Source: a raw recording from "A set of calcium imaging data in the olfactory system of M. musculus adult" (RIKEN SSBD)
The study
The authors use two-photon GCaMP imaging in living adult mice to compare activity in the olfactory system during nasal airflow and during odors at several dilutions, from sensory neurons to mitral/tufted cells.

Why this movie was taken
It is one trial of a concentration series (butyric acid and 'Hex' at 1:2700 and 1:300, plus blanks) collected to compare odors and dilutions; it was not chosen for what it shows. The mouse is tracheotomized, with artificial sniffing, inferred as one cycle per 0.6 s. GCaMP3 is in olfactory bulb mitral/tufted cells (inferred: dendrites in glomeruli). The odor is 'Hex' (hexanoic acid or hexanal) 1:2700, inferred from the file label. Stimulus times are not recorded; onset near 55 s is inferred from sampled trials of the series. Both panels show the same 509 x 24 µm strip. Top: fluorescence in gray. Bottom: dF/F against the mean of 48-53 s (black no change, red +30%, yellow +80%, white +150% or more, blue -25%, cyan -50%), with 4 µm blur. There are 207 frames, 0.106 s apart, each the mean of 3 scans, covering 48.0-69.8 s of a 73 s recording. Motion and bleaching are not corrected.

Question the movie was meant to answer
Does fluorescence along the strip change around the inferred odor time at this dilution, and if so where, when and in which direction?

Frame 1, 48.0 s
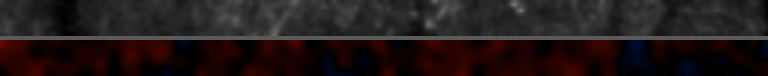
Mitral and tufted cells, the output neurons of the olfactory bulb, are resting before the odor, with GCaMP3 reporting calcium in what are probably their dendritic tufts. Each tuft normally collects glutamate within one glomerulus, where axons of sensory neurons sharing one odorant receptor converge, while periglomerular and short-axon cells inhibit and adjust that input. An odor therefore usually excites some glomeruli and leaves neighbours quiet or suppressed. Because the tracheotomy separates breathing from nasal airflow, each artificial sniff (about every 0.6 s) delivers odor, and in other work airflow alone can drive sensory neurons mechanically. The trial asks which stretches of this narrow strip respond to dilute 'Hex', expected near 55 s.

The baseline fluorescence shows mottled neuropil crossed by a few thin oblique processes, with small bright spots that may be dendritic varicosities or cut branches. Dark gaps are probably vessels or poorly labelled tissue between glomeruli; glomerular borders cannot be drawn with confidence.

Calcium sits slightly above the 48-53 s mean along much of the strip, with a few small patches slightly below it. This weak, broad excess could be sniff-coupled or spontaneous activity, early bleaching or noise; one frame cannot separate them. No domain stands out as strongly active.

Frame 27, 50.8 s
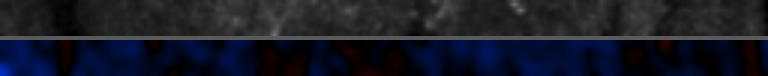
Mitral and tufted cells are still at rest, yet their calcium signal rises and falls with a steady 0.6 s rhythm that matches the artificial sniff. Peaks near 48.5, 49.2, 49.8 and 50.3 s alternate with troughs near 48.9, 49.5, 50.0 and 50.7 s, so the slight excess at the start and the widespread deficit now are neighbouring phases of one cycle rather than bleaching or separate events.

The swing is about 7% either side of rest beyond the central gap, and about 5% in a stretch some 50 µm wide just short of the oblique process and at both ends of the strip. It is barely 1-2% in the neuropil between the oblique process and the gap, with borders that probably separate glomeruli. Blank trials without odor show the same rhythm, so airflow is the likely drive; in other work clean-air inhalation activates some tufted cells (PMC6597857). Movement paced by the airflow explains it less well, because sideways shifts stay near 0.1 µm and a shift of the whole tissue should not stop at domain borders, though a small focus change cannot be excluded. The current dip is a sniff trough, not odor-evoked inhibition.

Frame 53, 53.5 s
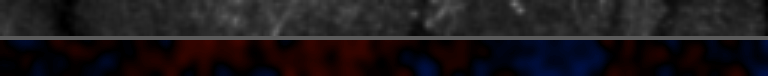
Before the expected odor, the mitral and tufted cells keep following the sniff rhythm, and no tuft settles into a sustained rise or fall. Peaks near 51.5, 52.1, 52.8 and 53.3 s alternate with troughs near 51.2, 51.8, 52.4 and 53.1 s. Beyond the central gap the peaks reach about 6-11% and the troughs about 3-8% below rest; the 50 µm stretch short of the oblique process reaches about 11% at 51.5 and 53.4 s. The faint excess left in the middle of the strip at 53.5 s is the end of the latest peak.

The neuropil between the oblique process and the central dark gap does not follow this rhythm. It drifts more slowly, to about 4% below rest at 52.0-52.4 s while its flanks rise, then about 4% above by 52.9 s. A shift of the whole tissue should move all stretches together, so the difference strengthens the case for separate glomeruli, one of them receiving little airflow-driven input. Uneven focus change could still add to these small signals.

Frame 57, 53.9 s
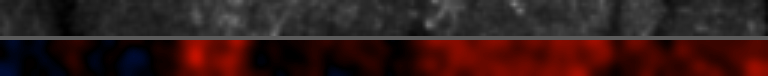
Mitral and tufted cells beyond the central gap and in a compact domain about 50 µm wide, just short of the oblique process, reach a sniff peak together, the strongest so far in the compact domain. The stretch beyond the gap goes from about 6% below baseline at 53.7 s to about 13% above it at 53.9 s, and the compact domain from near baseline to about 15%, with its brightest tufts near 25%. The peak falls on time, 0.6 s after the last, so this is a larger turn of the existing rhythm rather than a new kind of activation.

The neuropil between them stays almost flat, so the two regions probably include tufts of different glomeruli receiving stronger input than their neighbours. Sharp borders and steady landmarks make movement a weaker explanation, though a small focus shift remains possible.

A rise within about 0.2 s suits a synchronous volley of sensory input. It precedes the inferred 55 s onset by about a second and keeps the earlier timing, which favours airflow drive over odor; growing peaks could also reflect spontaneous change in excitability.

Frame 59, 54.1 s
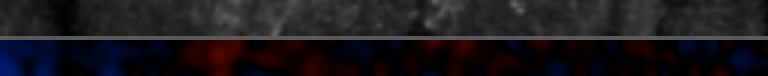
The volley ends as each previous one did: mitral and tufted cells beyond the central gap fall from about 13% above baseline to 9% at 54.0 s and are back near rest by 54.1 s. The compact domain before the oblique process still holds about 5%, while tissue at the end beyond the vessel-like gap slips to a deficit of about 5%, as it has in most sniff troughs.

Rise and fall together take about half a second, which fits one sniff-coupled volley ending as airflow stops and calcium is cleared. The fall is quick for GCaMP3, whose family is reported to decay over roughly 0.2-1 s (PMC4630588), so a slight focus change may contribute. It cannot be the whole cause, because the neuropil before the central gap hardly moves. Nothing here yet shows a sustained odor response.

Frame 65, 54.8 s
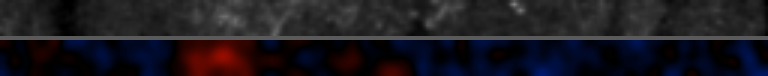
Mitral and tufted cells take their next sniff volley on time, about 0.6 s after the last, as expected if each artificial sniff drives them. Calcium beyond the central gap dips to about 3% below baseline at 54.2 s, climbs to about 12% by 54.5 s and is slightly below baseline now. The end beyond the vessel-like gap is still in deficit at 54.4 s and turns weakly positive at 54.6-54.7 s; its peaks have trailed the others by about 0.1 s throughout, which suggests later sniff timing.

The compact domain before the oblique process joins the shared peak at about 8%, falls to baseline at 54.7 s, then rises to about 11%, with its brightest tufts near 20%, while its neighbours are in their trough. The size is ordinary, but the timing is not: every earlier rise there came at the shared peak. This suggests a separately driven glomerulus, possibly receiving early odor input, though one frame cannot distinguish a response from flicker.

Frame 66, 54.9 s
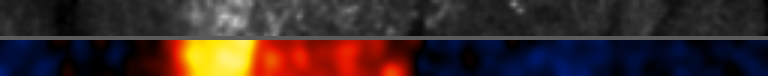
Mitral and tufted cells in the compact domain before the oblique process now respond strongly, almost certainly to the arriving odor. Their GCaMP3 signal climbs from about 11% to roughly 90% above baseline in 0.1 s, about six times any earlier swing, and the tufts brighten in the raw fluorescence while landmarks stay in place. Movement is therefore a poor explanation, and the off-beat rise at 54.8 s now reads as the start of this response, close to the inferred onset.

The neuropil from there to the central gap joins at roughly 25%, with spots near 45%, having shown only scattered weak patches a frame ago. It probably belongs to another glomerulus with weaker or slightly later input, though spillover from out-of-focus tufts could contribute. Its abrupt edge supports the gap as a glomerular border.

Beyond the gap, cells stay slightly below baseline, as at 54.8 s. This is where their sniff cycle normally dips, so it does not show lateral inhibition.

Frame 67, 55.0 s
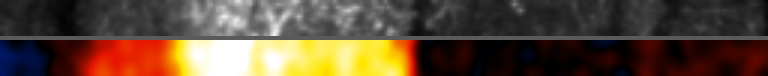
The odor volley now recruits mitral and tufted cells across three adjoining domains, one after another within about 0.3 s. The compact domain, which led, climbs from about 90% to around 150% above baseline. The neuropil from there to the central gap goes from about 25% to roughly 95-115%, and its fine processes brighten in the raw fluorescence, so spillover from the compact domain cannot account for most of it. On the other side, tufts toward the vessel-like gap go from near rest to about 33% in 0.1 s.

These steps probably reflect glomeruli whose receptors differ in sensitivity to 'Hex': stronger input fires cells sooner and crosses GCaMP3's detection threshold earlier. True latency differences are also possible, but 0.1 s sampling cannot separate the two.

The response still stops sharply at the central gap. Cells beyond it drift back to or slightly above baseline, as their sniff cycle would predict, so their earlier dip was probably not lateral inhibition.

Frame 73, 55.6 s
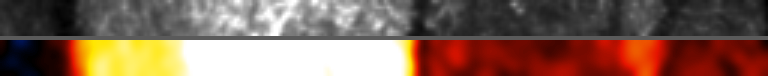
Mitral and tufted cells now sustain the odor response and strengthen it with a second sniff. Raw fluorescence shows the compact domain rising to about 180% above baseline at 55.2 s, dipping only slightly and reaching about 190% now. Between the oblique process and the central gap, calcium climbs to about 150-175%, sags to 125-145% at 55.4 s, then approaches or exceeds 190%.

Tufts toward the vessel-like gap show stepwise growth: about 58% at 55.1 s, a fall to 38%, then nearly 100%. Each volley arrives before calcium has cleared, so the signals sum, although stronger input on the second sniff would look similar.

Beyond the central gap, most cells swing only from baseline to about 15%, as they did before odor, so airflow could suffice. A slender stretch of brighter neuropil, about 25 µm wide, keeps a weak rise through the trough and then reaches about 40%. It is probably a weakly recruited tuft, but in the blank trial this stretch and the tissue beyond it also rise by 15-20% or more within the first second, so the air delivery itself may supply part of its drive.

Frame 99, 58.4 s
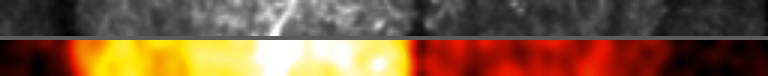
Mitral and tufted cells keep responding more than 3 s after the odor arrived, with one clear volley every 0.6 s and calcium that never clears between them. The current weaker level is the trough of such a cycle.

The compact domain, which led the response, is the first to weaken: its peaks decline from about 190% above baseline at 55.6 s to 160% at 58.1 s, and its troughs from about 145% to 105%. Tufts around and beyond the oblique process hold at 190-220% until about 57 s and decline less afterward, and tufts toward the vessel-like gap grow to 125% and stay there. Receptor adaptation or periglomerular inhibition could weaken the strongest responder first; in other work, habituation of glomerular odor responses was traced to reduced sensory input (PMC4585128).

Beyond the central gap, calcium peaks near 45% at 57.0 s and near 40% in later cycles, about three times its largest swing in the blank trial, so these cells are probably weakly odor-driven. The tissue past the slender stretch reaches at most 20%, less than in the blank, so its swing need not reflect odor. The slender stretch peaks near 57% at 56.9 s and by 58.4 s no longer stands out.

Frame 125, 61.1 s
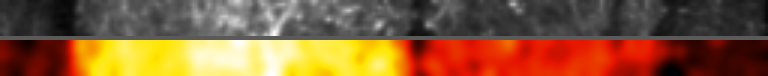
Mitral and tufted cells of one odor-driven domain lose a volley about 6 s after the odor arrived, the first sign that odor input is ending. Until 60.5 s every domain follows the 0.6 s sniff. At about 61 s the neuropil from the oblique process to the central gap, which had peaked at roughly 150-180% above baseline, keeps falling to about 75-100% and recovers only to 85-110%. Tufts toward the vessel-like gap manage about 87%, against 109% on the previous sniff. The compact domain still rises fully, from about 68% to 134%, and cells beyond the central gap still reach about 33%.

Before this the compact domain had gone on weakening ahead of its neighbours: its peaks fell from about 150% to 126% and its troughs from about 90% to 70%, while neighbouring peaks lost less. That suits adaptation or inhibition acting first on the most strongly driven glomerulus.

Within each sniff the compact domain peaks about 0.05-0.1 s before its odor-driven neighbours, but so small a lag does not explain a missing volley. Falling odor concentration, dropping below the neuropil's threshold first, is the likelier cause.

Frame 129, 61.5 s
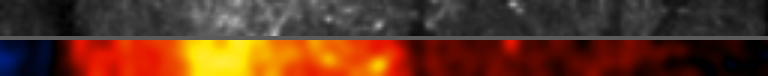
Mitral and tufted cells outside the compact domain lose calcium steadily after a last, weak volley at 61.1 s, so effective odor input to them has probably ended. Neuropil toward the central gap falls from about 85-110% to 43-52% above baseline by 61.5 s, and tufts toward the vessel-like gap from 87% to about 32%, with no recovery. The compact domain falls to about 67% and has already regained 84%, beginning its next sniff volley on schedule.

The compact trough is no deeper than the two before it, at about 70%, so for this glomerulus the fall is an ordinary pause between sniffs. For its neighbours it is the deepest fall since the response developed. Their smooth decline is what calcium clearance without new input should look like, and the clean contrast with the compact domain makes a general focus shift a poor explanation.

Beyond the central gap, the weak response drops from about 33% to 11%, a sniff trough slightly lower than recent ones. Some bright spots before the gap stay above their surroundings, possibly varicosities retaining more calcium.

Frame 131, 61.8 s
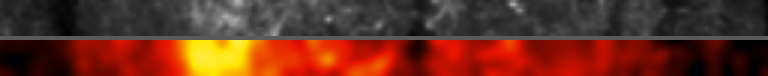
Mitral and tufted cells now behave in opposite ways across the central gap, so strong odor drive has probably ended in the gap's former responders while another input, perhaps airflow with a trace of odor, continues beyond it. Calcium beyond the gap doubles, from about 11% to 23% above baseline in 0.2 s. Meanwhile, neuropil between the oblique process and the gap keeps sinking, to roughly 30-37%, and tufts toward the vessel-like gap reach about 21%, their lowest since the response developed.

The compact domain peaks at about 95% at 61.7 s, so its rebound was real, but this volley is well below the 134% of the sniff before. The same sniff no longer lifts the neighbouring odor-responsive tufts at all, as expected if odor is being cleared or input has adapted.

A uniform focus shift cannot explain opposite changes, although tilt could. The rise beyond the gap is less than twice its largest swing before the odor, so airflow may account for much of that signal.

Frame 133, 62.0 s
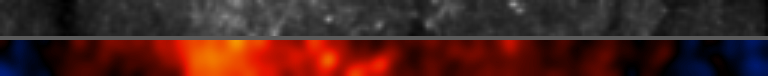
Mitral and tufted cells now lose calcium in every domain, as expected if odor drive has largely ended and the tufts are clearing what they accumulated. The compact domain falls from about 82% to 46% above baseline in 0.2 s, its lowest since onset. No delayed rise follows in its neighbours: tufts toward the vessel-like gap drop to about 10%, and neuropil before the central gap to about 20-27%, where small bright spots stay near 50%. These spots may be varicosities that clear calcium more slowly. The neighbours' smooth decline since 61.1 s, losing about two thirds of the signal in 0.4 s, lies within the decay range reported for GCaMP-type sensors (roughly 0.2-1 s, PMC4630588), so clearance alone can explain it.

Beyond the central gap, the brief rise of 61.8 s falls to about 10%, the next trough in the sniff rhythm, and both ends of the strip dip slightly below baseline as they did in troughs before the odor; this mild deficit is not evidence of inhibition. Another volley failing to lift the tufts would better distinguish odor offset from an ordinary trough.

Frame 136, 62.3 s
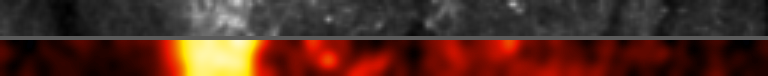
Mitral and tufted cells in the compact domain fire another strong volley while their odor-responsive neighbours stay weak, so input to this probable glomerulus has not ended, and my 62.0 s reading of waning drive does not hold there. Calcium climbs from about 46% to 68% above baseline in 0.1 s, then reaches about 111-115%, more than on the previous sniff. The tufts brighten in the raw fluorescence while landmarks stay put, which makes movement a poor explanation.

Neuropil toward the central gap stays near 16-20%, and tufts toward the vessel-like gap near 8-10%. Residual odor probably still drives the most sensitive glomerulus while falling below its neighbours' threshold; incomplete odor clearance from the nose was also suspected in other work with artificial inhalation (PMC6597857). Airflow alone is unlikely, because in the blank trial this domain never exceeds about 20%. Persistent activity after odor within the bulb remains possible, as reported in awake mice (PMC13066794). The sharp borders argue that spillover contributed little to the neighbours' earlier responses.

This rise begins roughly 0.6 s after the one near 61.5 s, as expected for sniff-coupled input. Cells beyond the gap dip, then reach about 17% by 62.3 s, a step later than the compact domain.

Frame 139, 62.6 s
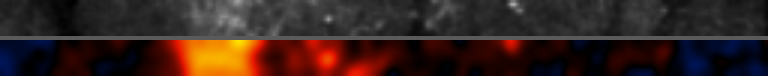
Mitral and tufted cells in the compact domain lose calcium after their solitary volley, as expected if sniff-driven input pauses and the tufts clear what they accumulated. Their signal falls steadily from about 115% to 60% above baseline in 0.3 s, reaching a trough one sniff period after that of 62.0 s and somewhat above it. The timing supports sniff-locked input to this glomerulus more than a rebound or a single spontaneous burst.

Beyond the central gap, the weak rise holds near 18% at 62.4 s and then falls to about 3%, again just after the compact domain has begun to decline. Both ends of the strip dip slightly below baseline, as before the odor, so lasting inhibition is not shown.

A few bright spots stay near 30-45% throughout, down from about 50% half a second earlier. Such steadiness against the falling compact domain argues against a large focus shift, and their slow decline still fits varicosities that clear calcium more slowly than their surroundings.

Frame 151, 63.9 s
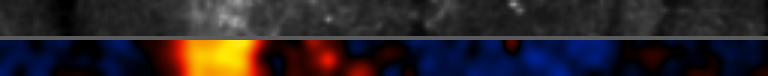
Mitral and tufted cells in the compact domain keep firing sniff volleys without clear weakening, so this probable glomerulus still receives strong input about 9 s after the odor arrived. Calcium rises from about 60% to 124% above baseline at 62.8 s, falls to roughly 70% by 63.2 s, returns to about 121% at 63.5 s, falls to 61% at 63.8 s and is already rising again now. Troughs about 0.6 s apart match the artificial sniff. If lingering odor sustains the drive, too little has cleared to shrink these volleys.

The neuropil toward the central gap settles closer to baseline, apart from the slowly fading bright spots, which fits loss of effective odor drive there. Beyond the gap, cells reach only about 9% and then 4% at successive peaks, about 0.1 s after the compact domain's, and their troughs deepen to about 7% below baseline. That is no lower than their troughs before the odor; weak inhibition is possible, but bleaching or focus drift would explain the slow decline as well.

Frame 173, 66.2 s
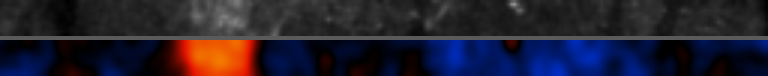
Mitral and tufted cells in the compact domain are still driven in sniff volleys about 11 s after the odor arrived, but the volleys are now weaker. Four peaks, 0.6 s apart, decline from about 111% above baseline at 64.1 s to 98-100% at 64.6, 65.3 and 65.9 s, and the troughs between them sink from about 54% to 44% at 66.2 s. Residual odor may be clearing, or input adapting.

The small bright spots in the neuropil before the central gap, near 30% at 63.9 s, have almost returned to baseline. Such a smooth fade supports slow calcium clearance, though drift could also fade them.

Beyond the gap, cells approach baseline at or about 0.1 s after the compact domain's peaks and dip to about 8-11% below it in the troughs. Inhibition acting directly with each volley would predict the opposite timing. A similar late deficit develops in the blank trial, so shared airflow modulation on a bleaching or drifting baseline fits better than odor-evoked inhibition.

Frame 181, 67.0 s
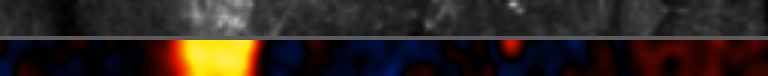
Mitral and tufted cells in the compact domain fire two more volleys, so this probable glomerulus is still driven about 12 s after the odor arrived. Calcium climbs from about 44% to 88% above baseline by 66.4 s, falls to 43% by 66.8 s, and is back near 88% at 67.0 s. These peaks are below the 98-100% of the previous volleys, so the weakening noted at 66.2 s continues, through odor clearance or adaptation.

Beyond the central gap, the deficit of up to about 10% persists as each compact-domain rise starts, then lifts about 0.1 s later. Later sniff timing could explain this lag. At 66.5-66.7 s, as the deficit lifts, a second branch beside the oblique process there brightens, then fades, as it has after some earlier sniffs. Sniff-driven calcium in that dendrite would do this; a slight focus change could too, although the tissue shifts sideways by no more than about 0.2 µm. The compact domain starts rising before the branch appears, so its volleys remain best read as calcium.

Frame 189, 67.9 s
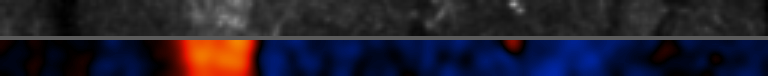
Mitral and tufted cells in the compact domain complete another sniff cycle, so this probable glomerulus is still driven about 13 s after the odor arrived. Calcium slips from about 88% above baseline to 77% at 67.2 s, drops to about 43% by 67.4 s, returns to roughly 82% at 67.6-67.7 s and is down to about 44% and still falling now. The peaks stay 0.6 s apart and have shrunk by only a few percent since 66.5 s, so whatever weakens them, odor clearance or adaptation, is acting slowly.

The neuropil from there to the central gap, formerly strongly odor-driven, stays about 3-7% below baseline at both peaks and troughs. Slow inhibition is possible, but bleaching or drift would explain such a small, steady deficit more simply.

Beyond the gap, the deficit lifts close to the compact domain's peaks, with a lag of at most about 0.1 s, and returns to about 8% in the troughs. Shared sniff drive explains this; tissue movement remains possible.

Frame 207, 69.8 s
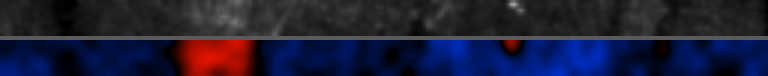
Mitral and tufted cells in the compact domain still receive sniff volleys about 15 s after the odor arrived, but on a declining calcium level. Three peaks, 0.6 s apart, reach about 74, 70 and 69% above baseline at 68.2, 68.8 and 69.4 s, while the troughs sink from about 34% at 68.0 s to 26% at 69.2 s and 22% at the end. Each swing stays near 35-45%, so the sustained component probably fades faster than the phasic drive, through odor clearance or adaptation. Bleaching may add to the decline.

Beyond the central gap, the deficit is about 11% at the compact domain's troughs and largely lifts at its peaks, again favouring shared sniff modulation over direct inhibition; the blank trial shows a similar late deficit.

For this trial, the response was excitatory, began near 54.8 s and spread across adjoining domains. Only the compact domain remained strongly driven after 62 s; lasting suppression is not established.

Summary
Mitral and tufted cells gather sensory input in glomeruli and carry it out of the olfactory bulb; GCaMP3 reports calcium in what are probably their tufts. Before 54.8 s, calcium in some domains swung by about 5-7% in a steady 0.6 s rhythm, probably driven by airflow, since blank trials show it too. A compact domain about 50 µm wide then activated, reaching roughly 90% above baseline by 54.9 s and 190% by 55.6 s. Its neighbours followed within about 0.3 s, so strong activation spanned the tissue between the vessel-like and central gaps; cells beyond the central gap later peaked near 45%. The response pulsed with every sniff, weakening first in the compact domain. About 6 s after onset, near 61 s, the neighbours lost their volleys and their calcium decayed smoothly, perhaps because odor delivery ended. The compact domain alone kept firing a volley every 0.6 s, peaking near 115-124% at 62.3-63.5 s and 70% near 69 s. Sniff-locked input probably drove them, with residual odor sustaining the most sensitive glomerulus, though no sniff trace confirms this.

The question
Yes: fluorescence rises near the inferred odor time. The rise starts in the compact domain at 54.8 s, spreads between the two gaps by 55.0 s and remains strong there until about 61 s. A weaker rise beyond the central gap averages 28% against 3% in the blank trial, so most of it depends on odor. Toward the far end the tissue rises less than in the blank, so nothing there can be credited to 'Hex'; the slender stretch rises in both, more with odor. By 62.6 s, strong activity is confined to the compact domain, which is still about 22% above baseline at its last trough. Late deficits elsewhere cannot be called inhibition: the one beyond the gap also appears in the blank, and bleaching and motion are uncorrected. The movie and its blank answer where, when and in which direction clearly for the strong increase, less so for weak changes; stimulus times are unrecorded and each condition was compared in one trial.

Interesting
1. The compact domain outlasts its neighbours by at least 8 s. It does the same in the 1:300 trial and stays below 20% in the blank, so the persistence is very likely real and depends on 'Hex' rather than airflow alone. Its tufts may belong to a glomerulus with a high-affinity receptor sensing residual odor; slow receptor deactivation or activity sustained within the bulb could also explain this. Record odor concentration at the nose and compare sensory axon calcium.

2. The same domain leads at 54.8 s, and within each sniff of the odor period it peaks about 0.05 s before the tufts toward the vessel-like gap and 0.1 s before the central neuropil, with nearly identical lags at 1:300. Stronger input may reach threshold sooner, or its receptors may meet odor earlier; slower calcium build-up in its neighbours could also delay their peaks. The lead is convincing, its cause is not. Faster imaging aligned to recorded sniffs would test this.

3. Before odor, the 0.6 s rhythm is strong beyond the central gap, moderate in the compact domain and nearly absent in the neuropil between them. Airflow-sensitive input that differs between glomeruli would produce this. Sideways movement is too small to explain it, but a small focus change is not excluded, so confidence is moderate. Trials with airflow stopped, and a calcium-insensitive reference fluorophore, would separate them.

